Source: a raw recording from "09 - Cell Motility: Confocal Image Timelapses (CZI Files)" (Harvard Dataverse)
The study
Live cells carrying a constitutive red reporter were imaged hourly in hydrogels (3D culture inferred). Species, cell type and gel composition are not stated. Conditions are Control, Stiff and CondMed (inferred: untreated, stiffened gel, conditioned medium), each with three gels and three fields per gel, in four sessions.

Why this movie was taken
It is one of many fields collected for tracking cell motility; this is Control, gel 2, field 3. Confocal, 10x/0.30; 10 frames, 1 h apart, labelled hours 65-74 (file clocks suggest up to 1 h earlier; what hour 0 marks is unknown). Both panels show one 639 µm field, 1.07 µm/pixel. Left (grey): red reporter, maximum projection of 27 planes (nominal step 5.67 µm), so depth is lost. Right: the same signal in red over brightfield (middle plane only), used to track gel drift. Drift is uncorrected: motion shared by the whole field is gel or stage drift. Cells can brighten or fade by moving into or out of the imaged depth. The brightest parts saturate. Lack of red does not mean lack of reporter. Large round outlines in brightfield are unidentified.

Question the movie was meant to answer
How, if at all, do cells in a control hydrogel move or change shape over these hours, once shared drift is discounted?

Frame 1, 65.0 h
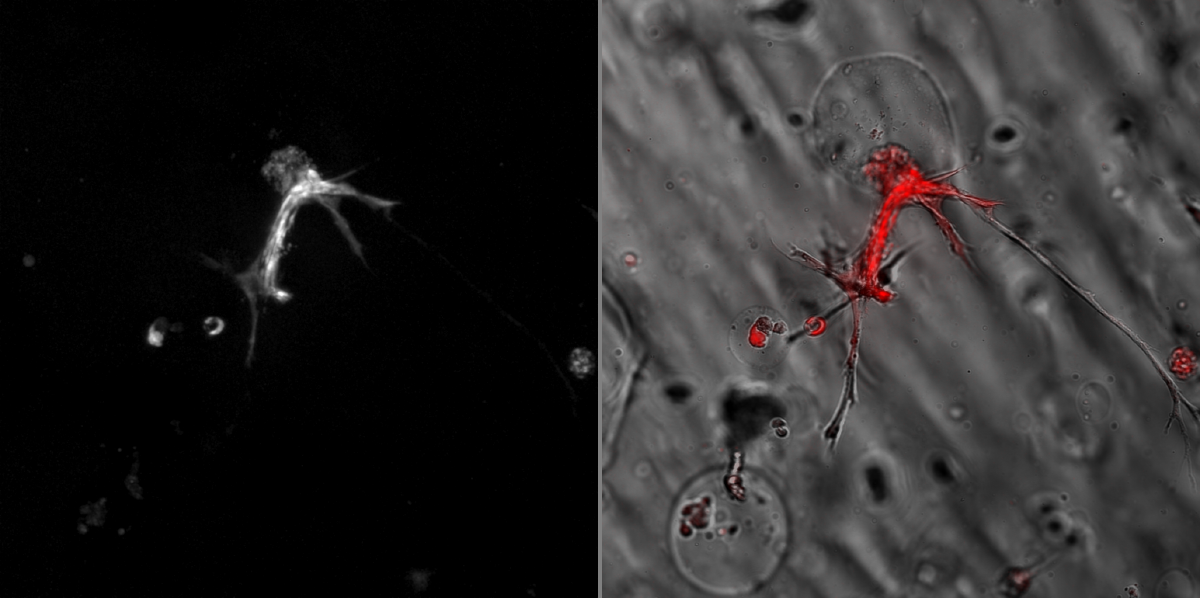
The system is a mesenchymal-looking cell, or possibly a few cells pressed together, embedded in a soft, probably 3D matrix. In other 3D gels, such cells extend actin- and microtubule-supported protrusions, grip the matrix through integrins, pull with myosin, and advance only if they can degrade, deform or squeeze through the network. The constitutive reporter shows where cell material lies; it does not report motility or signalling. Hourly imaging asks whether the cell body translocates or its arms just extend and retract, once gel drift is subtracted.

At 65 h the main cell is already well spread and highly polarised. Its bright trunk, roughly 120 µm long, carries lengthwise streaks, possibly bundled cytoskeleton or several aligned cells, and splits into tapering arms at both ends. At the upper end these include a thin straight spike, roughly 40 µm long, reaching the edge of a large round outline. Brightfield follows one thin process, faint in the reporter, for nearly 300 µm to a fork, one branch of which runs on to the edge of the field, so the cell probes far beyond its body. Arms pointing in several directions leave no obvious leading end. The granular clump at the upper end, overlapping the round outline, could be blebbing membrane, debris or a second, dying cell. Nearby compact and ring-shaped bodies put out no reporter-filled arms and are probably rounded or dying cells or fragments, although the ring overlies a straight process from the trunk's base. One frame cannot show movement.

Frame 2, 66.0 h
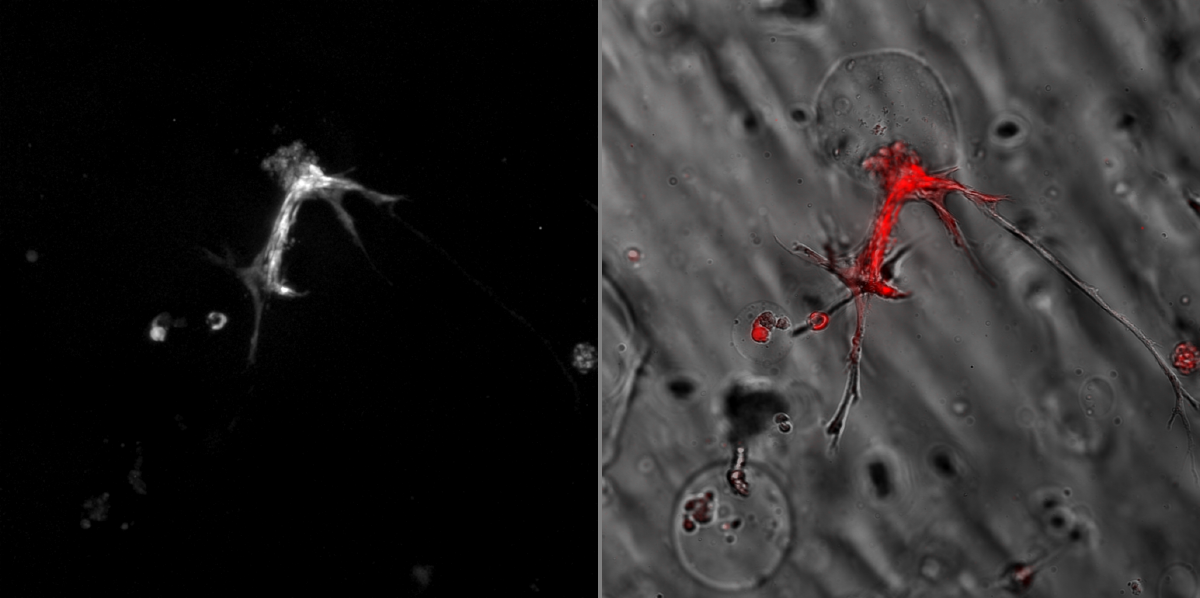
The cell is probing locally while its body stays put. Once the shared drift of about 6 µm is subtracted, the trunk holds its position, so there is no translocation this hour.

Growth and withdrawal happen at once. The short, blunt foot at the lower end of the trunk has become a pointed spike roughly 15 µm longer. At the upper end, the middle arm now carries a fine tip perhaps 20–30 µm longer, probably by actin-driven extension, yet its thicker outer half loses nearly half of its reporter signal, so cytoplasm is probably withdrawing toward the trunk while a thin tip reaches on. Beside the round outline, the upper spike shortens by roughly 10–15 µm in both reporter and brightfield, probably because its tip lost its grip, though tilt could contribute. The very long process and its fork keep their shape and reach, which suggests they are stably anchored or lie in an existing path through the gel.

The granular clump has rearranged its lobes, which slightly favours blebbing membrane over inert debris, but does not settle whether it belongs to this cell. The compact and ring-shaped bodies mainly drift and put out no arms, consistent with rounded or dying cells or fragments.

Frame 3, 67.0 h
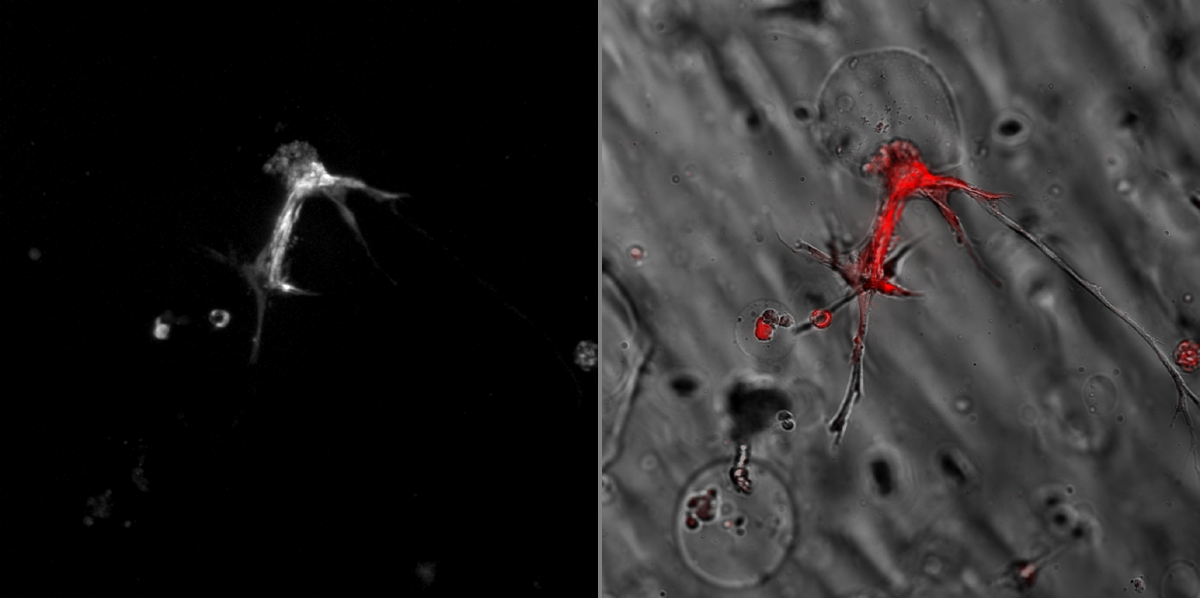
The cell drops one probe and lengthens another, while its body stays anchored. The trunk only follows the shared drift of about 4 µm, so there is no translocation.

The upper spike beside the round outline, which shortened last hour, is now gone from the reporter, and brightfield keeps only a faint line there. It has probably been withdrawn by actin disassembly and myosin pulling, though tilting out of the imaged depth is possible.

The spike at the trunk's lower end has advanced roughly another 10 µm beyond drift, and its tip is straighter and narrower. Growth at the same site for a second hour makes sustained actin-driven extension more likely than a brief tilt into view. Force from a firmly gripped tip would eventually pull the body, but the trunk shows no response, so this spike is probably a probe so far. The middle upper arm keeps its new fine tip but carries still less reporter behind it. The long process and the arm descending from the lower end mostly just drift, consistent with stable anchorage.

The granular clump has become more rounded, its lobes rearranged again, which keeps blebbing or a dying neighbour plausible.

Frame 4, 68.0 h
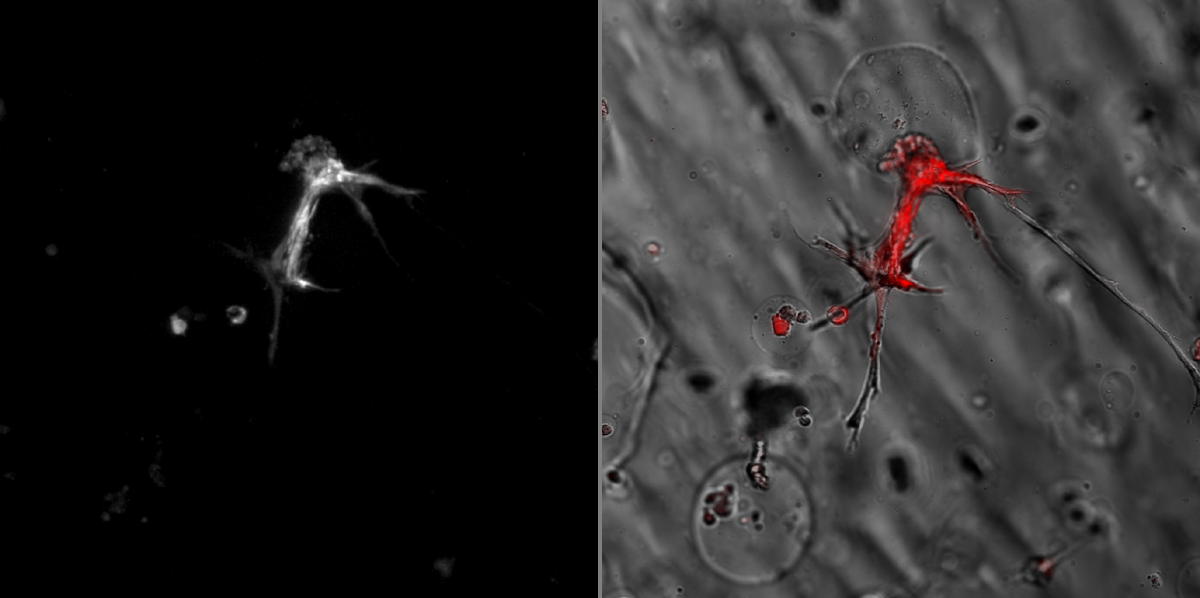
The cell sends a probe back out at a site it had just abandoned, while its body remains anchored. The compact bodies, round outlines and trunk all move together by about 19 µm, a larger shared drift than in earlier hours, so the trunk again shows no translocation of its own.

Beside the granular clump, a thin, reporter-filled spike again points toward the edge of the round outline, roughly 25 µm beyond its base and sharp in brightfield too. It lies along the line of the spike that was lost at 67 h. Actin-driven extension has probably restarted there, perhaps along a channel left in the gel; a process tilting out of the imaged depth and back would look similar.

The spike at the trunk's lower end gains only a few micrometres this hour. Its growth has nearly paused without pulling the body along, which supports probing over committed advance. In the arm descending from the lower end, the reporter-filled part reaches about 4–5 µm farther along a process that brightfield already showed, so cytoplasm is probably creeping into it. Drift now carries most of the long process's fork out of the field, so only its nearer part can be seen to hold. The clump keeps rearranging its lobes, so blebbing remains possible but its ownership is unresolved.

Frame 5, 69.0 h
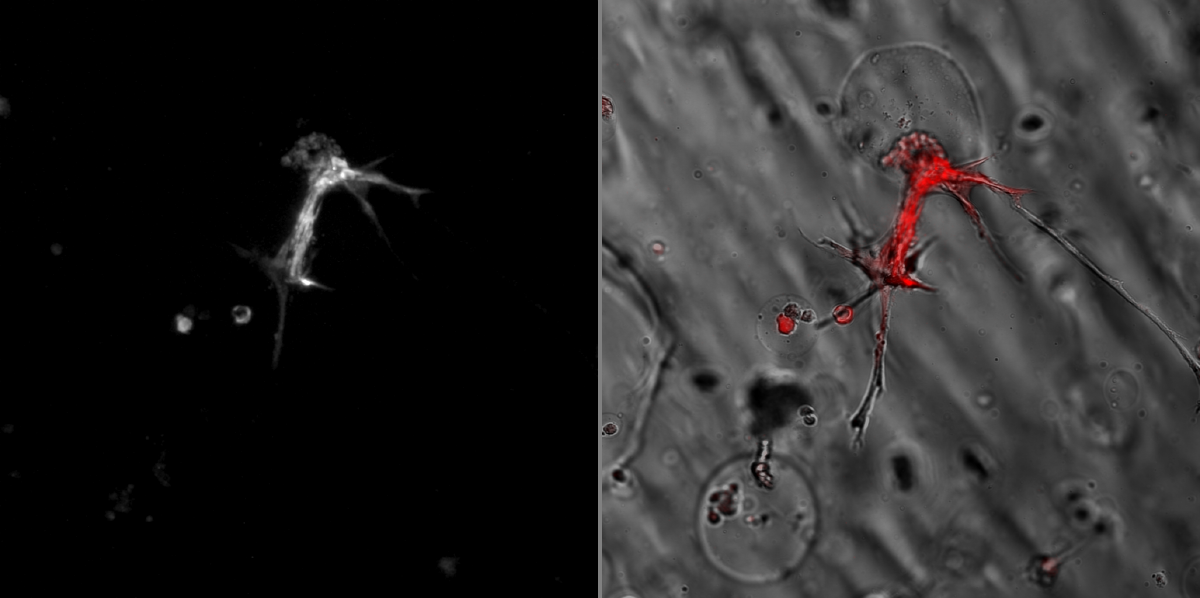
The cell withdraws one probe while pushing another outward, and its body stays anchored. The spike at the trunk's lower end, which nearly paused last hour, now retracts: the compact bodies and round outlines drift only about 5 µm, yet its tip moves back toward the trunk, a net loss of roughly 12 µm. It probably lost its adhesion to the matrix, so actin disassembly or myosin pulling withdrew it, although a tip tilting out of the imaged depth could contribute. The trunk itself only drifts, so the spike behaved as a probe, not a leading edge.

At the upper end, the regrown spike beside the round outline persists and reaches about 10 µm farther beyond drift, with a faint tip in brightfield, so it nearly regains its length at 65 h. That persistence favours real growth over a passing focus change. The middle upper arm keeps its fine tip, but its outer half now holds only about a quarter of the reporter it had at 65 h, measured against the compact bodies, so cytoplasm has probably drained back toward the trunk. In the descending arm, by contrast, the reporter front creeps on by another 5 µm or so.

The clump opens around a darker centre, still consistent with blebbing, while the compact body shows no arms.

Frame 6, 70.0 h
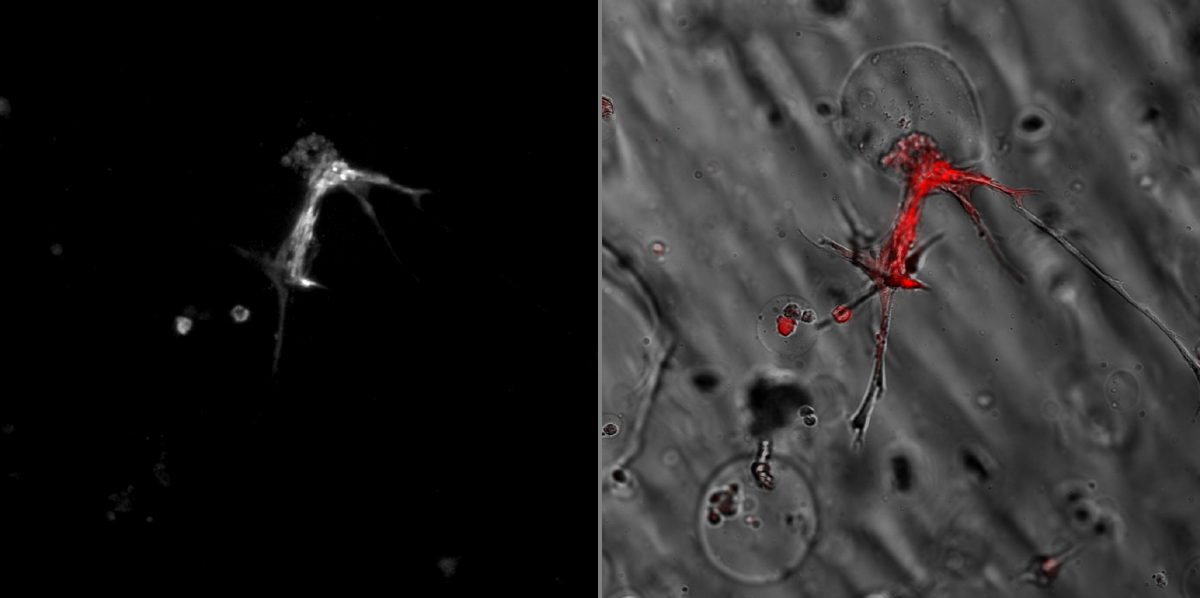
The cell loses its upper spike again, and its body still stays put. The trunk and surrounding gel shift by less than 1 µm, so there is no translocation.

The spike beside the round outline, which had regrown by 68 h and was still reaching outward at 69 h, is now gone from the reporter and no longer sharp in brightfield, a loss of roughly 35 µm within the hour. This is its second disappearance from the same site. It probably failed to hold the matrix and was withdrawn by actin disassembly and myosin pulling. The neighbouring arm looks blunter and slightly fuller near its base, so the spike may instead have folded against it; a tilt out of the imaged depth is less likely but possible.

The lower spike also keeps shortening, by about 8 µm, so both recent probes ended without moving the body. In the descending arm, the reporter front advances about another 4 µm, although the reporter looks dimmer than at 65 h in the compact bodies too; imaging therefore cannot explain the advance, and slow filling with cytoplasm is the likelier cause. The middle upper arm and the visible part of the long process keep their reach. The granular clump keeps its darker centre and changes little.

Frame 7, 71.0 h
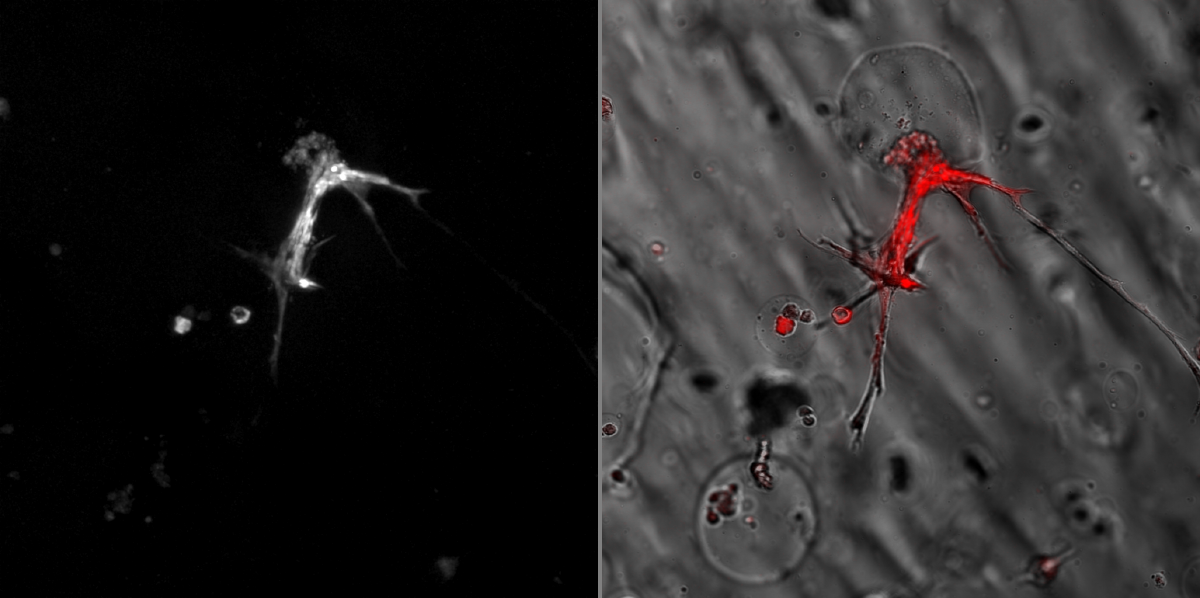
The cell's body stays anchored while it again redistributes its probes. The trunk and compact bodies shift by only about 1 µm, so there is no translocation.

A straight spike, roughly 25–30 µm long, now shows in the reporter on the lower trunk's flank, angled back toward the upper end. Brightfield has shown a dark process there since 65 h, so this is an existing protrusion that filled with cytoplasm or came into better view, rather than one built from nothing. Reporter signal rises across the field, in the compact bodies and long process alike, so imaging contributes; without an actin or volume marker, filling cannot be separated from it.

Despite that gain, the middle upper arm ends about 15–20 µm short of its earlier faint tip, and brightfield agrees. Its thin tip, the last outpost of an arm that has been losing cytoplasm, has probably let go of the matrix and withdrawn. The lower spike shortens by only a few micrometres more. The reporter front in the descending arm moves on by a few micrometres, and the granular clump barely changes.

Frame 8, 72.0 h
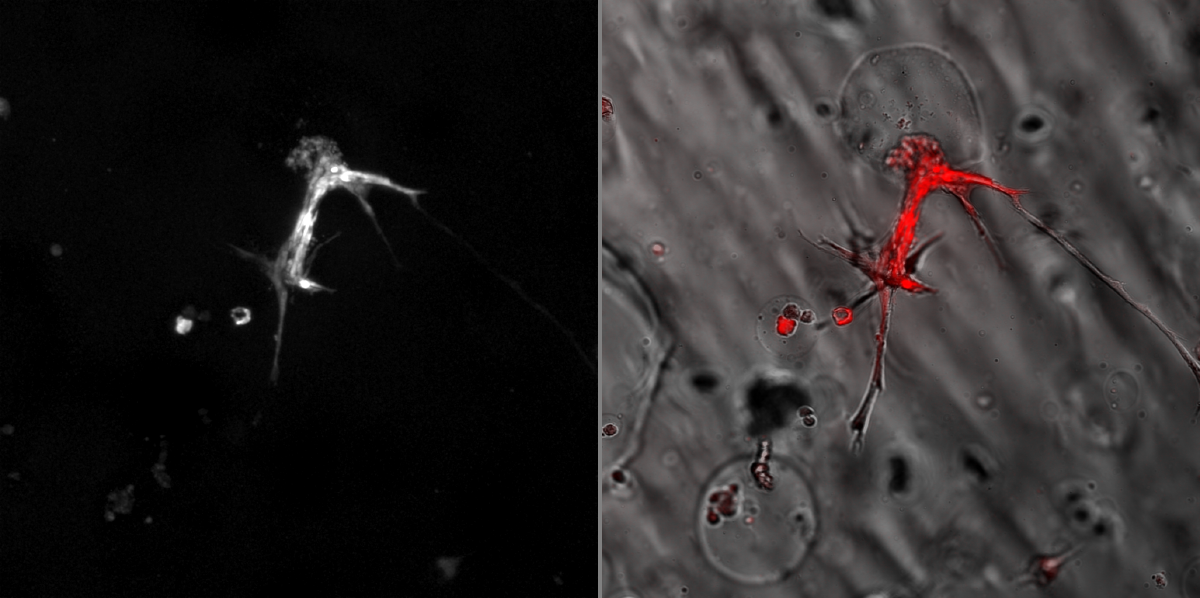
The cell is probing again at its lower end, while its body stays anchored. The trunk and compact bodies both shift by only about 1 µm, so there is still no translocation.

The lower spike, which had been shortening since 69 h, sends out a fine new tip, a net gain of roughly 13 µm that brightfield also shows. Its bright base stays where it was. Actin-driven extension has probably restarted at this site, so the earlier retraction did not end its use as a probe.

The flank process is now thinner and curved, and can be followed closer to the lower trunk. Its tip lies about 5–7 µm farther out, so it is probably flexing and growing slightly, though a change in tilt could contribute.

In the descending arm, the reporter front moves on by several micrometres, continuing an advance that began while the image was dimming, so cytoplasm is probably still entering this established process. The long process keeps its path and also looks brighter, but its signal is so faint that the general gain in brightness could account for this. The middle upper arm loses only a few micrometres.

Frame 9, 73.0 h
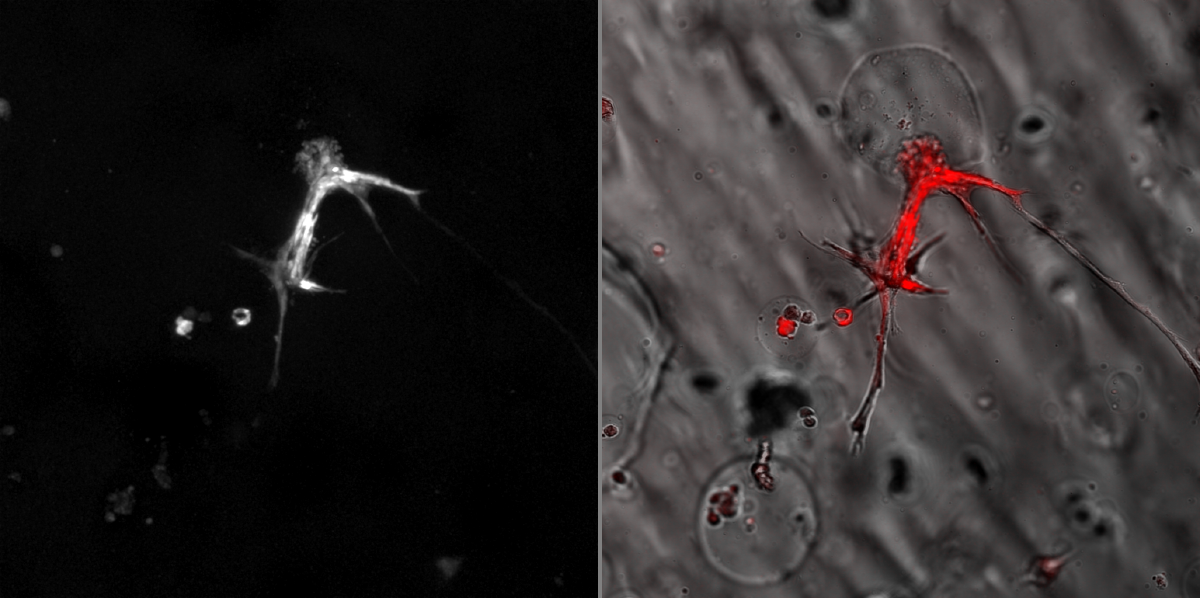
The cell is extending probes at both ends at once, while its body stays anchored. The compact bodies drift by only about 1 µm and the trunk no more than that, so there is still no translocation.

The middle upper arm sends a hair-thin tip roughly 20-25 µm farther, continuing its earlier direction and ending almost exactly where its previous tip had stood. Actin-driven extension has probably resumed, perhaps along a channel left in the gel, so its withdrawal at 71 h was temporary; a faint tip returning to the imaged depth could contribute. The lower spike gains roughly another 10 µm while its bright base stays fixed, so the regrowth that began at 72 h has persisted for a second hour.

At the trunk's base, brightfield also shows a fine process with a forked end, roughly 40 µm long, running beside the descending arm where none was visible an hour before. The reporter does not show it. It is probably a new, thin protrusion holding little cytoplasm, although it may have moved into the middle plane. The trunk does not follow these tips, which favours exploration over committed migration.

The granular clump draws in its outer lobe by about 10 µm and fills its darker centre, again compatible with blebbing. The flank process barely changes.

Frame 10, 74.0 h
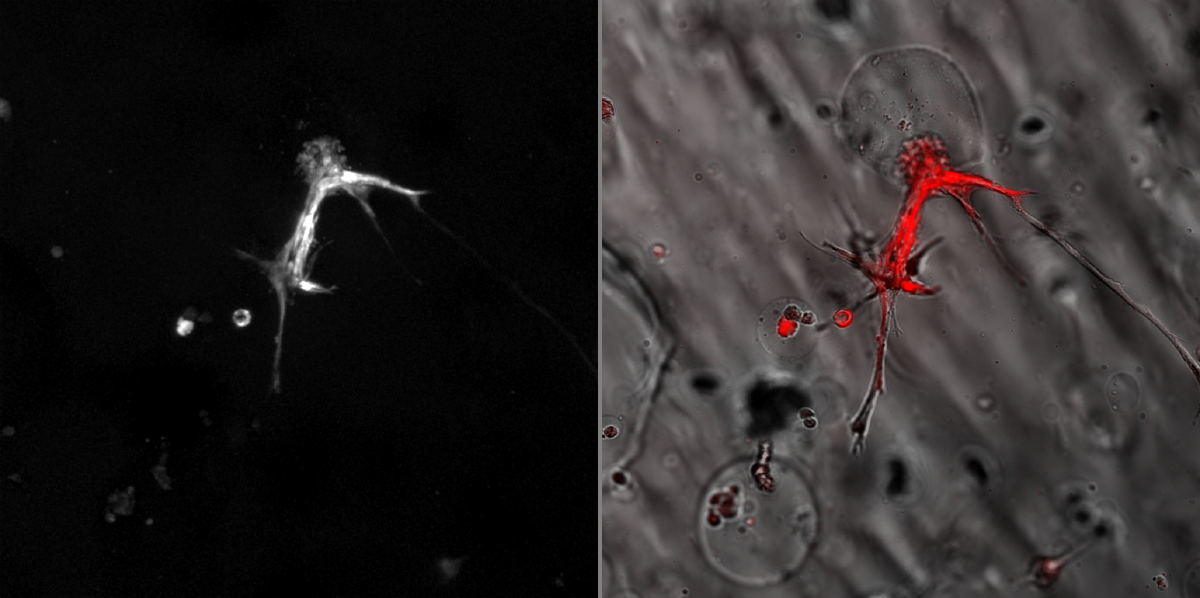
The cell withdraws two probes while keeping others, and its body stays anchored: compact bodies and trunk both shift by about 1 µm or less. The lower spike loses the roughly 10 µm it gained last hour and ends in two short points over an unmoved base. Its tip probably lost its grip and was pulled back. The flank process also shortens by roughly 10-15 µm, though tilt could contribute. The middle upper arm keeps its fine tip and reaches a few micrometres farther, which favours real growth over a passing focus change. The fine forked process beside the descending arm persists in brightfield with its tips slightly shifted, so it too was more than a flicker.

The separate reporter-positive cell near the lower edge still holds a thin process in brightfield, roughly as it has since the first hours, so it shows no new probing.

Over these nine hours the main cell cycles short-lived probes around older arms, without measurable translocation. Its contents shift instead: the middle upper arm has lost about four fifths of the reporter in its outer half, relative to the compact bodies, while reporter has advanced almost 40 µm along the descending arm. Firm anchorage or confinement by the gel could explain the still body; the movie cannot separate them.

